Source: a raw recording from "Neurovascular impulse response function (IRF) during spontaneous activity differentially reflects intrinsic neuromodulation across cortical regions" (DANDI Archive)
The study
The authors use widefield imaging of dorsal cortex in awake, head-fixed mice to ask how spontaneous neuronal activity, blood haemoglobin and released neuromodulators relate to one another, while pupil, whisking and body movement track arousal.

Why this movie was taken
It is one of many resting-state recordings, not chosen for its content and possibly uneventful. Female Thy1-jRGECO1a mouse with an implanted cannula; no stimulus, and no drug is stated. Window over one hemisphere, anterior up (the picture may be rotated or mirrored). Three panels of the same field: left, population neuronal calcium (jRGECO1a); middle, norepinephrine (GRAB-NE); right, total haemoglobin (blood volume; dilating vessels brighten). Brightness is change from each pixel's clip median; contrast is fixed within this movie. 54 s excerpt of a 10 Hz recording, 181 frames, 0.3 s apart; in the middle and right panels every other frame is interpolated. Single cells are not resolved; fluorescence is corrected for haemoglobin absorption but vessel artefacts can remain; motion and bleaching are not corrected. No spatial scale. Logged behaviour (2 s means): pupil largest at 12-16 s (50-52%; recording median 42), smallest at 50-52 s (34%); body movement highest at 12-14, 16-18 and 22-24 s.

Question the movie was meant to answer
How do cortical calcium, norepinephrine signal and blood volume vary in space and time during spontaneous activity, and does their relation change with arousal?

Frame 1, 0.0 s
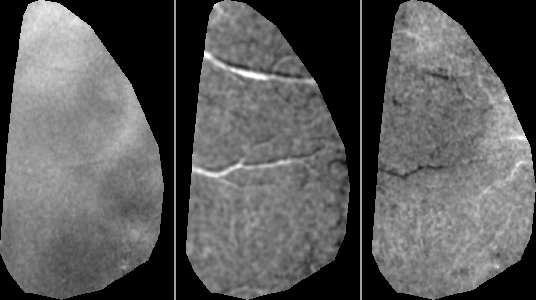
The dorsal cortex of an awake mouse is at rest here, and the film follows three linked parts of it. Excitatory neurons carry jRGECO1a, so each calcium pixel pools the activity of many cells and their processes. Locus coeruleus axons release norepinephrine across the cortex, sensed by GRAB-NE. Pial and penetrating vessels set the blood volume, read as total haemoglobin. In other work, local activity dilates arterioles about a second later, while norepinephrine, which rises with arousal, can constrict them; the experiment asks how these influences combine as arousal drifts.

At this moment, neuronal calcium is unevenly distributed: it is above its clip median in anterior cortex and in a curved band near the lateral edge (taking the straight edge as the midline), and lower in patches of posterior and posterolateral cortex. Different cortical networks are therefore at different activity levels. Norepinephrine is nearly uniform and close to its median across the tissue; the sharp lines follow large vessels and are probably residual haemoglobin or motion artefact, not release. Blood volume is modestly higher laterally and posteriorly, with some lateral vessels bright, while a transverse vessel in mid-cortex is below its median. Calcium and blood volume match only partly, but one frame cannot show their lag.

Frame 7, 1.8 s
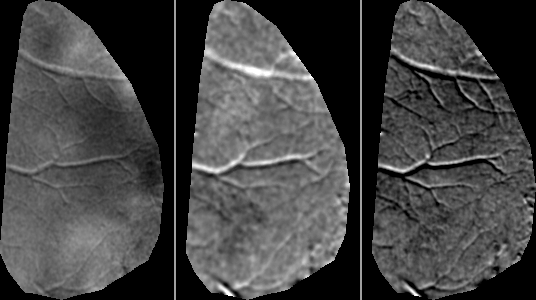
Groups of cortical neurons fire in brief, local bouts rather than as one unit. The raised anterior calcium collapses within 0.3 s. A posterolateral population then becomes active, its calcium spreading forward along the lateral edge to peak near 0.9 s, alongside a second anterolateral focus. Both fade over a few hundred milliseconds; by 1.8 s mid-lateral cortex is below its median, while a weaker posterior patch and the anterolateral margin are active. This is probably recurrent excitation, spreading locally and through long-range connections before inhibition ends it, though thalamic or whisker input could also contribute.

Blood volume shows no matching foci yet: the lateral elevation seen early fades, and tissue between vessels falls below its median by 1.8 s. Norepinephrine rises slightly in the tissue. The brain has probably shifted, because the same vessels gain paired light and dark edges in all signals, so neither small change can be securely read as release or constriction.

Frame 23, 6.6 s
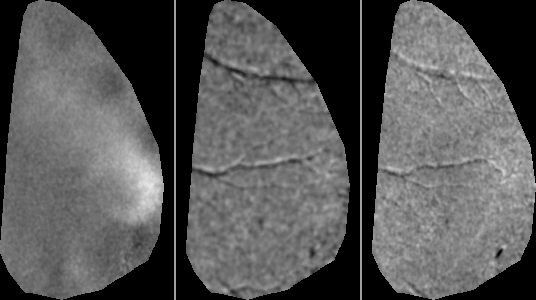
Neurons in lateral cortex fire in repeated bouts, alternating with wider lulls. At 2.7 s calcium falls below its median over most of the hemisphere, sparing small lateral foci. Strong lateral activity follows at 3.3 s, occupies posterolateral patches at 4.2 s and peaks along the lateral margin at 4.8 s. A broader arc toward medial and anterior cortex is active at 5.1 s, activity drops again by 5.7 s except at the lateral margin, and at 6.6 s that margin is strongly active. The shifting pattern suggests changing network recruitment; the lateral focus is probably somatosensory cortex, driven by whisker input or by internally generated activity.

Blood volume rises from 4.2 s to a peak at 6.0 s, most in lateral cortex, then eases. The peak comes about 1.2 s after the strongest lateral bout, as expected of delayed dilation, though motion and a brain-wide rise contribute, because every region gains some blood. Norepinephrine signal stays within about 0.4% of its median in the tissue, so the small rise at 1.8 s was probably artefact, and these bouts need no visible norepinephrine surge.

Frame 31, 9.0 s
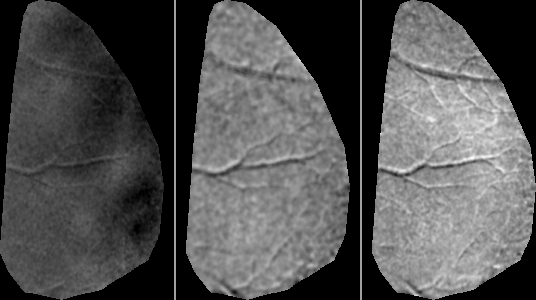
Cortical neurons shift their activity from the lateral margin to central cortex, then fall broadly quiet while blood volume rises. The lateral bout shrinks to a small posterolateral focus by 6.9 s. At 7.5 s a strong population is active just behind the anterior transverse vessel, and by 7.8 s calcium is raised more medially, with a separate posterolateral spot. After fading, activity returns at 8.7 s in small anterolateral and central foci, and at 9.0 s calcium is below its median across the hemisphere, lowest posterolaterally. This probably reflects shared withdrawal of excitation, though imperfect haemoglobin correction could deepen the drop.

Blood volume dips around 7.5-7.8 s, then climbs to 9.0 s, most strongly in central-to-lateral tissue between the large vessels. Its overlap with the 7.5 s calcium focus, about 1.5 s later, supports delayed neurovascular dilation. Norepinephrine signal also rises slightly and diffusely by 9.0 s: possibly early release, but haemoglobin crosstalk or motion could produce it.

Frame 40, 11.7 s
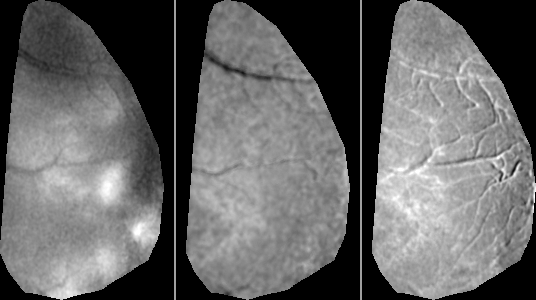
Neurons switch from brief marginal bouts to broad recruitment across the hemisphere, just as the logs approach the movement and pupil peak that starts at 12 s. Calcium rises in a mid-lateral focus at 9.6 s, then along the anterolateral margin at 9.9 s with a posterolateral spot. At 10.5 s medial-central and posterior populations are briefly active while anterior and anterolateral cortex falls quiet. At 11.4 s the medial-central population returns with a posterolateral focus, and by 11.7 s discrete mid-lateral and posterior foci join, but anterior cortex remains low. This probably reflects movement-related and arousal input.

Blood volume falls until 10.8 s, then is raised by 11.4 s, most in medial-central cortex. That is about a second after the 10.5 s bout in the same tissue, so delayed local dilation is plausible. Other regions also gain blood, so shared arousal drive or motion, evident in the doubled lateral vessels, contributes.

Norepinephrine signal begins to rise across the whole hemisphere, by about 0.7% at 11.4 s. A rise this uniform fits diffuse release from locus coeruleus axons as arousal builds, though a haemoglobin-correction error would be hard to tell apart while blood is changing too.

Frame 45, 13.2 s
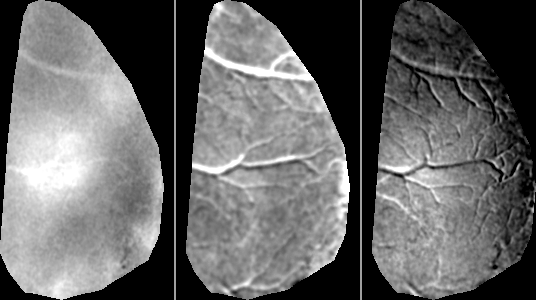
Neurons in medial-central cortex enter a sustained active state as logged movement and pupil size peak. Their calcium builds from 12.3 s, surges at 12.6 s together with an anterolateral extension and two lateral foci, eases, and is strong again by 13.2 s; far lateral cortex stays comparatively low. This focus probably includes movement-related sensorimotor populations, held active by motor, sensory and arousal inputs.

Blood volume peaks medially at 12.0 s, then falls across the window, but least where neurons are firing. By 13.2 s anterior and lateral cortex are 1.0-1.7 uM below median while medial-central and posteromedial cortex remain 0.6-0.7 uM above it, so local dilation appears to oppose a shared loss. Major vessels develop dark cores; in other mice large draining veins lose blood early in locomotion (PMC11931294). Venous outflow or arousal-driven constriction could therefore explain the shared part.

Norepinephrine signal is now about 1.1% above its median throughout the tissue, not only along vessels, in parallel with the pupil. That is what diffuse release would look like. However, a movement bout raised the signal as much in a control mouse whose sensor is designed not to respond to norepinephrine, so release is plausible rather than established. The faint posteromedial arc overlies the filled vessels there and is probably haemoglobin error.

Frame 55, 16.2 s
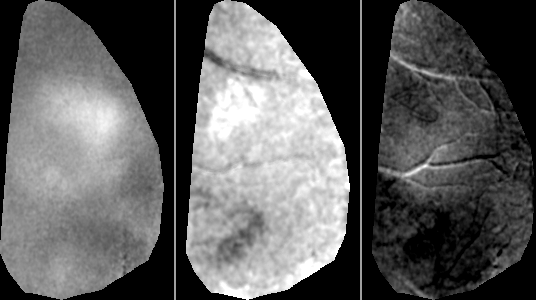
Arousal and local neuronal activity now seem to pull the cortical vessels in opposite directions. Medial-central neurons stay active until 14.7 s, with recruitment extending anterolaterally from 14.4 s. That activity then collapses, the lateral margin fires at 15.3-15.6 s, and an anterolateral-central population takes over by 16.2 s.

Blood volume rises around the mid-cortical transverse vessel, clearest at 15.0-15.6 s, as expected if the sustained calcium drove delayed local dilation. Elsewhere blood stays depleted, recovering partly near 15 s and reaching its low at 16.2 s, deepest posteriorly, so protection by local dilation was central by then.

Norepinephrine signal has been climbing hemisphere-wide since about 11 s, reaching 2.0% at 15.0 s and 2.6% at 16.2 s as logged movement increases again. It began rising before blood started to fall at 12 s, so noradrenergic constriction is compatible with the order. Release from locus coeruleus axons is plausible, because the whole tissue takes part and blood changes little in some of it. The sharp peak at 16.2 s coincides with the deepest blood volume and is probably inflated by haemoglobin error, as is the posterior dip. A non-responding control sensor also rises during movement, so the cause stays unproven.

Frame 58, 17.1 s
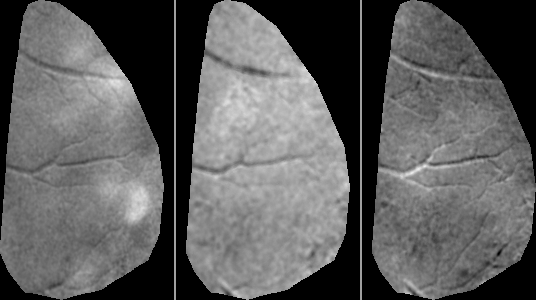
Cortical vessels refill across the whole window while norepinephrine signal loses its sharp peak but stays high. Blood volume rises within one 0.6 s sample, most in the depleted posterior tissue, and is near its median by 16.8 s. A recovery this broad and fast probably reflects a body-wide pressure or venous-outflow change with movement, or tissue displacement, more than local arteriolar dilation.

Norepinephrine signal falls from 2.6% at 16.2 s to 1.3% at 16.8 s, and its posterior dip fills in with the blood. That mirroring, and a decay fast for norepinephrine clearance and sensor unbinding, mark the peak itself as mostly haemoglobin or motion error. What remains is a hemisphere-wide elevation of more than 1%, brightest behind the anterior vessel. Slow decay is typical of GRAB-NE and follows the pupil in other work (PMC10089924), so sustained release remains plausible.

Neurons change networks independently of this recovery. Central calcium fades by 16.5 s, a weak band remains behind the mid-cortical vessel at 16.8 s, and by 17.1 s a compact posterolateral population and an anterolateral one fire together, probably linked sensorimotor areas.

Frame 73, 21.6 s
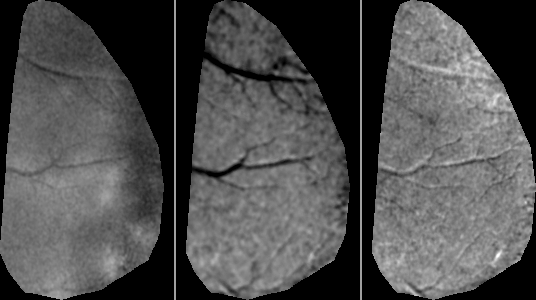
The cortical vessels have not settled. They lose blood volume across the hemisphere by 18.0 s, refill by 19.2 s, lose it again by 20.4 s and end slightly above median at 21.6 s, most anterolaterally. The refilling at 17.1 s was therefore one swing in a series, probably paced by pressure or venous outflow.

Norepinephrine signal stays raised by 1.0-1.8% across the hemisphere until 21.0 s, including 1.6% at 19.2 s when blood is above median, so it is not simply the inverse of blood volume. This outlasts the logged movement of 16-18 s and is compatible with slow clearance after arousal-related release, though unproven. It drops to its median at 21.6 s. A patch behind the anterior vessel is brighter when blood is low (18.0, 20.4 s) and weaker at each refill, so that local excess is probably haemoglobin error.

Neurons keep switching networks: posterolateral (18.0-18.6 s) beside a deeply quiet lateral margin, mid-lateral (19.2 s), broad anterolateral (20.1 s), then a compact anterolateral focus (21.0 s). The anterolateral blood rise at 21.6 s fits delayed dilation after that activity.

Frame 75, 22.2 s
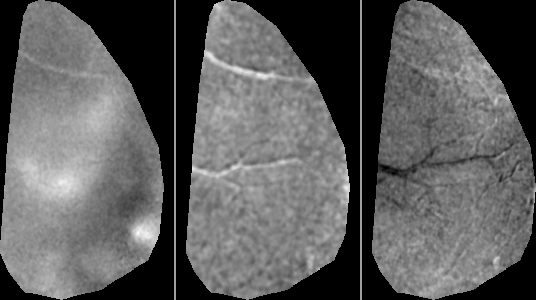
Neurons in two separate cortical regions become active together as the next logged movement bout begins (22-24 s). By 21.9 s calcium rises just behind the mid-cortical vessel, in a band reaching anterolaterally, and at the posterolateral margin. By 22.2 s the central activity has extended medially and the posterolateral focus is strong and compact, while lateral tissue between them stays low. Joint onset without activation between them suggests shared input or long-range connections linking sensorimotor areas, rather than a wave crossing the cortex.

Vessels lose a little blood at the same time: about 0.3 uM in the tissue, no more than the ordinary swings here, with the mid-cortical vessel itself darkening most. In other mice large draining veins lose blood at locomotion onset before cortex fills (PMC11931294), so early venous emptying is plausible, as is displacement. Any dilation driven by the new calcium would come later.

Norepinephrine signal flips from low to high along the major vessels, which mirrors haemoglobin, but the tissue also rises by about 0.8% in all regions. A second arousal-related release is possible; one sample during a blood change cannot establish it.

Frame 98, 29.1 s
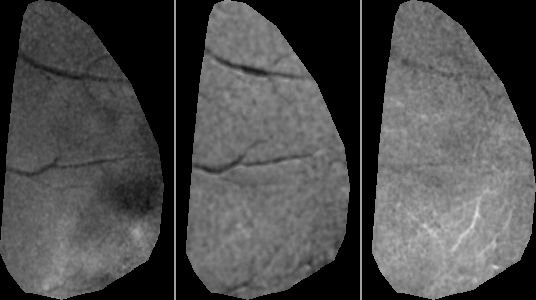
Neurons across much of the hemisphere join the movement-associated activation, then settle into smaller bouts. By 23.4 s calcium is strongly raised anterolaterally, behind the mid-cortical vessel and at the posterolateral margin; it concentrates laterally at 24.6 s, then falls by 25.2-25.8 s. Central blood volume is raised by 22.8 s and stays regionally highest through 24.0 s, closely matching the earlier calcium pattern, as delayed local dilation predicts, although doubled vessel edges show displacement. Posterior cortex is depleted from 23.4 s until 25.8 s.

After a lateral-margin bout at 27.6 s, a posterior-central population and a posterolateral one fire at 27.9 s. By 29.1 s branching posterolateral vessels and surrounding tissue are brighter, without clear paired edges, while calcium has faded. This fits delayed dilation, probably of arterioles.

Norepinephrine signal rises again with this movement, to 1.7% across the tissue at 24.0 s, then declines unevenly to its median by about 29 s as movement and pupil subside. This second slow rise and fall resembles the first, and fits arousal-related release with gradual clearance. Movement alone also raises a non-responding control sensor, and faster dips alongside blood changes are probably correction error, so the source stays unproven.

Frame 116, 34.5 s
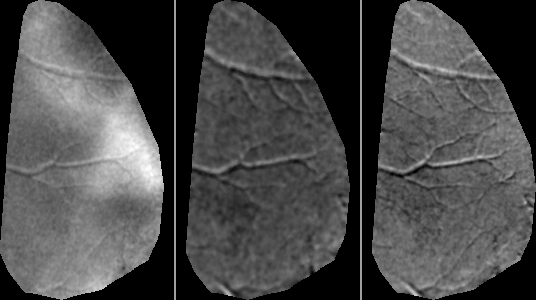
Neurons pass activity between lateral cortical networks, separated by a wide lull. An anterolateral population fires strongly at 30.0 s. By 30.6-30.9 s the lateral margin and a central focus behind the mid-cortical vessel are active, while tissue just behind the anterior vessel falls below its median through 31.8 s, perhaps from inhibition or withdrawn input. The lateral margin fires strongly again at 32.4 s. Activity is then broadly low by 33.6 s except anteromedially; at 34.5 s a strong lateral population returns, with a band reaching anteromedially.

Blood volume swings across the whole window, high at 30.0 and 33.6 s and lower at 31.2 and 34.8 s. Vessels brighten hemisphere-wide at 30.0 s, so the posterior rise at 29.1 s may have been the start of a shared change rather than purely local dilation. Paired edges show that displacement contributes at 34.5 s.

Norepinephrine signal slides from near its median at 30 s to about 1.3% below it at 34.2 s, across the hemisphere and through both high and low blood volume. Waning release as movement settles is possible; bleaching or correction error could also explain it.

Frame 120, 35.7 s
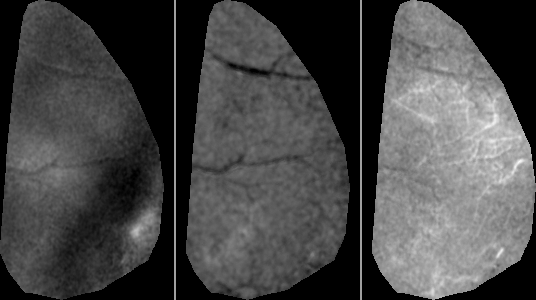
Lateral arterioles dilate about a second after neurons in the same region fired, a regional neurovascular response. The lateral population is still active at 34.8 s. By 35.1 s its margin falls silent while activity occupies an arc just inside it, reaching anteromedially, probably a bout spreading inward and leaving inhibition or withdrawn input behind. That arc fades by 35.4 s, and at 35.7 s a compact posterolateral population fires beside a deeply quiet band, with weak medial-central activity.

Blood volume in lateral cortex has turned upward by 35.4 s, earliest in one lateral vessel. By 35.7 s fine branching vessels between the two transverse vessels are filling, the territory of the arc, without paired edges, so displacement is an unlikely cause. The transverse vessels do not brighten and are probably veins. The rise also extends across posterior cortex, so a shared component contributes.

Norepinephrine signal recovers slightly in tissue from its 34.5 s low, which argues against bleaching as the cause of that low; its changes along vessels still give no secure sign of release.

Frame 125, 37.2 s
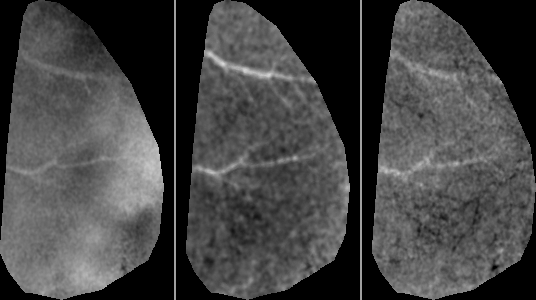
Cortical blood appears to move from arterioles into veins. The fine lateral vessels are fullest at 36.0 s and weaken by 36.6 s, as the two transverse vessels brighten. By 37.2 s tissue and fine posterior vessels are below their median while the transverse vessels stay raised. This order supports my reading of them as veins and fits arterioles narrowing again as downstream veins fill, though paired edges in the norepinephrine panel at 36.6 s show displacement.

Meanwhile neurons reverse the lateral silence. The posterolateral bout strengthens, extends forward along the margin at 36.3 s and fills much of the quiet band by 36.6 s; an anterolateral population peaks at 36.9 s. By 37.2 s mid-lateral cortex is active and the original focus quiet, probably a recurrent spread. Any dilation it drives would come later.

Norepinephrine signal stays roughly 0.5-0.9% below its median, and dips further behind the anterior vessel while vessels there are full, which is probably local haemoglobin error. Its posterior fall at 37.2 s accompanies blood loss, so withdrawal is unproven.

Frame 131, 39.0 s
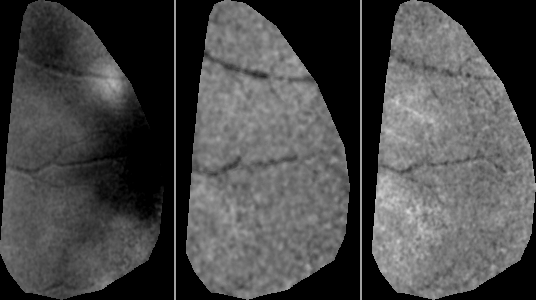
Lateral neurons repeat an earlier sequence: a posterolateral population fires, then an anterolateral one, within a mostly silent margin. The mid-lateral bout shrinks to the margin by 37.5 s and gives way to deep silence at 37.8 s. A compact posterolateral population fires at 38.1 s and stays active through 38.7 s; by 39.0 s it is quiet and an anterolateral population is active, about two seconds after its 36.9 s peak. Recurrent drive bounded by inhibition, linked through long-range connections, is plausible, as is repeated whisker input.

Blood volume is low across the window until 38.4 s, with paired vessel edges showing displacement. Lateral cortex loses least, staying 0.3-0.5 uM above the rest of the window at 37.8-38.4 s, about a second after its 37.2 s bout, so local dilation is probably present but hidden by the shared fall. Medial tissue then rises; at 39.0 s fine vessels behind the anterior vessel are filled while the transverse vessels are dark, as expected if arterioles open before veins fill.

Norepinephrine signal rises broadly, by about 1.2% from 37.2 to 38.4 s, starting before blood recovers; its posterior dip fills alongside blood, so release remains unproven.

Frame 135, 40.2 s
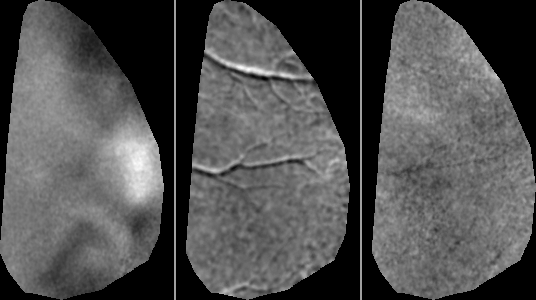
Lateral neurons escape their deep silence and fire strongly, while the populations that flanked them go quiet. The silence retreats by 39.3 s as the anterolateral focus lingers, and at 39.6 s activity is briefly broad across medial-central and posteromedial cortex. A small focus at the lateral margin then grows into a strong bout by 39.9 s, which broadens inward by 40.2 s. This rebound probably reflects waning inhibition plus recurrent or whisker-related drive. Behind it, calcium forms an arc around a quiet posterior patch at 39.3 s and again at 40.2 s, perhaps visual areas recruited separately.

Blood volume stays raised medially through 39.6 s, when the mid-cortical transverse vessel brightens, then falls centrally by 40.2 s. This again fits arterioles filling before veins, but vessel edges show some displacement. Lateral dilation has not yet followed the new bout.

Norepinephrine signal flips from dark to bright mainly along vessels, with paired edges and flat tissue, so displacement or correction error is likelier than release.

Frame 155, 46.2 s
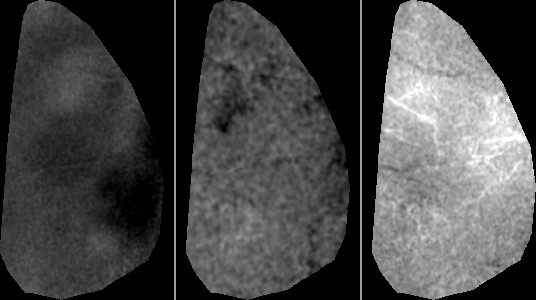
Lateral arterioles dilate after the strong 39.9-40.8 s bout, the response the previous note was waiting for. Lateral blood rises by 40.8 s and fine branching lateral vessels are fullest at 41.4 s, where they remain raised at 42.3 s as the wider rise fades. Medial vessels also brighten at first, so a shared component contributes. Neurons shrink to small foci at 41.1 s, but the lateral population fires strongly again at 41.4 s.

Anterior cortex then activates strongly at 42.0 s, followed by a posterolateral focus (42.3 s), the lateral margin (43.2 s) and a very strong posterolateral population (44.1 s). Central and lateral activity collapses by 45.3 s, while blood is still near median, so the silence is not simply haemoglobin error. By 46.2 s calcium is low hemisphere-wide, deepest over the recent bout, probably from inhibition plus withdrawn excitation.

Blood volume rises broadly by 46.2 s, in lateral and medial fine vessels. This combines plausible delayed dilation with a shared rise, perhaps as arousal wanes toward the 50-52 s pupil minimum. Norepinephrine signal stays 0.3-1.2% low from 42 s, which could mean less constriction, but its dark patch behind the anterior vessel recurs when nearby vessels fill (41.4, 46.2 s), favouring local haemoglobin error.

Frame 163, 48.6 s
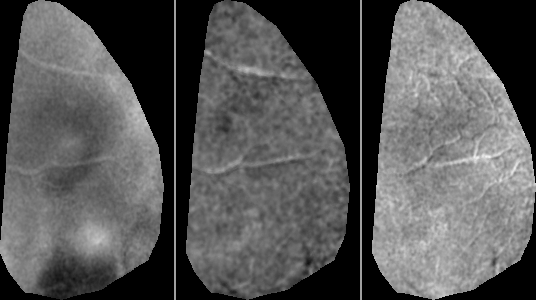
Neurons now recruit a chain of populations running backward along lateral cortex, each bout leaving silence behind it. An anterolateral population fires at 46.5 s. By 47.1 s it is deeply quiet and a strong mid-lateral bout fills the front of the earlier silence. This fades into an oblique inner band, followed by a compact posterolateral focus at 47.7 s and a second posterior one at 48.3 s, while anterior and central cortex fall silent. By 48.6 s most of that cortex has recovered, but the posterior edge is silent. Alternating excitation and inhibition or withdrawn drive is plausible, resembling slow travelling activity known at low arousal; the pupil nears its minimum.

Blood volume falls by 47.4 s, then partly recovers. Transverse vessels brighten as fine medial vessels empty, but paired edges show displacement, so vein filling and lateral dilation are uncertain.

Norepinephrine signal reaches its lowest level of the movie so far at 48.0 s, about 1.4% below median, and recovers within a second. The brief extreme is probably partly haemoglobin or motion error, on a plateau that has been low for several seconds. The dip behind the anterior vessel shallows with the blood at 47.4 s and deepens as it refills, which favours haemoglobin error there.

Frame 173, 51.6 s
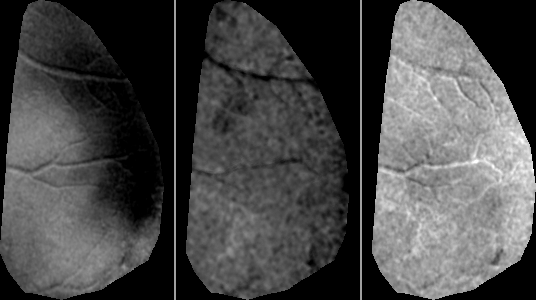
Lateral neurons swing between strong firing and deep silence as the pupil reaches its minimum. Medial-central cortex is silent at 49.2 s but recovers within 0.3 s, as foci fire behind the mid-cortical vessel and posterolaterally. Silence then deepens in lateral cortex by 50.1 s. Broad recruitment follows at 50.7 s, strongest posterolaterally; by 51.0 s activity is concentrated farther forward along the margin, and at 51.3 s much of the hemisphere is briefly active again. By 51.6 s lateral and anterolateral cortex is profoundly quiet while medial cortex stays active, so the silence is regional. Blood volume was much lower during the similar 50.1 s silence, so haemoglobin error alone is unlikely. Local up and down states of low arousal could explain the swings, but lateral silence was as deep at 39.0 s, when the pupil was larger.

Blood volume climbs from its 49.2 s low, beginning before the 50.7 s bout, so a shared drive or displacement contributes. The extra lateral filling at 51.6 s fits delayed dilation.

Norepinephrine signal stays 0.5-1.0% below its median throughout, with no clear trend as blood rises. Low release at low arousal is plausible but unproven. The dip behind the anterior vessel fades at low blood volume and returns with filling, which favours haemoglobin error there.

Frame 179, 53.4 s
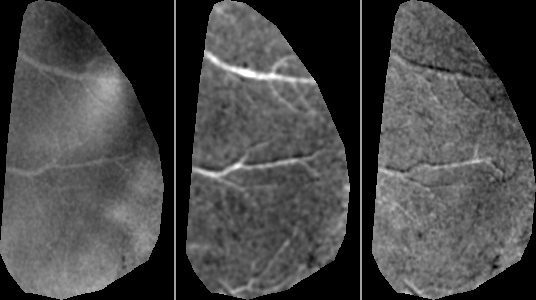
Medial arterioles fill after medial neurons fired, a regional match between activity and delayed dilation. Medial calcium, still high at 51.6 s, subsides by 51.9 s as a branching posteromedial vessel and a medial streak behind the anterior vessel begin to fill. They peak at 52.2-52.5 s without clear paired edges. Blood volume then falls hemisphere-wide by 53.4 s, after displacement appears at 52.8 s, so pressure or movement probably adds to arteriolar recovery.

Lateral neurons leave their silence in stages. A posterolateral focus ignites at 52.2 s behind the remaining quiet patch, strengthens and moves forward; an anterolateral population joins at 53.1 s and dominates by 53.4 s. This repeats the 38-39 s order, suggesting a recurring pathway.

Norepinephrine signal darkens behind the anterior vessel and forms a posteromedial arc as these vessels fill, and both fade with the blood. Haemoglobin error explains them best, including probably the arc at 13.2 s. The later vessel brightening gives no secure sign of release.

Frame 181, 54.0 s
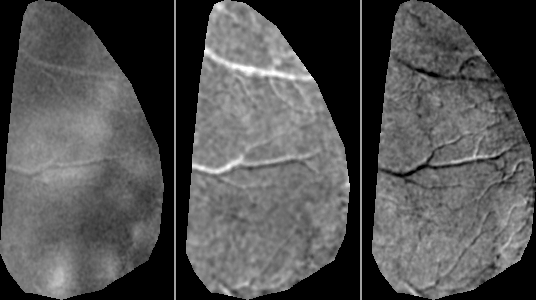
Neurons hand activity from the anterolateral population to central cortex while separate posterior populations ignite. The anterolateral calcium weakens and broadens inward by 53.7 s, as compact foci fire at the posterolateral margin and near the posteromedial edge. By 54.0 s central activity straddles the mid-cortical vessel, the posteromedial focus persists beside a second posterior spot, and the quiet zone has moved inward from the lateral margin. The inward shift resembles 39.3-39.6 s, which supports a recurring pathway, but the renewed posterolateral firing differs, so the sequence is not fixed. The separate posterior onset suggests shared or long-range input, perhaps into visual areas.

Cortical blood volume is nearly steady after its fall to 53.4 s: anterior cortex stays lowest while lateral and posterior cortex recovers slightly. Paired vessel edges show displacement, and dilation from these bouts would come after the clip ends.

Norepinephrine signal rises by about 1.2% across the tissue between 53.4 and 54.0 s, most anteriorly, although blood hardly changes. Haemoglobin error alone is therefore an unlikely cause. Renewed release is possible as the logged pupil widens after its minimum, but a single sample taken during displacement cannot show it.

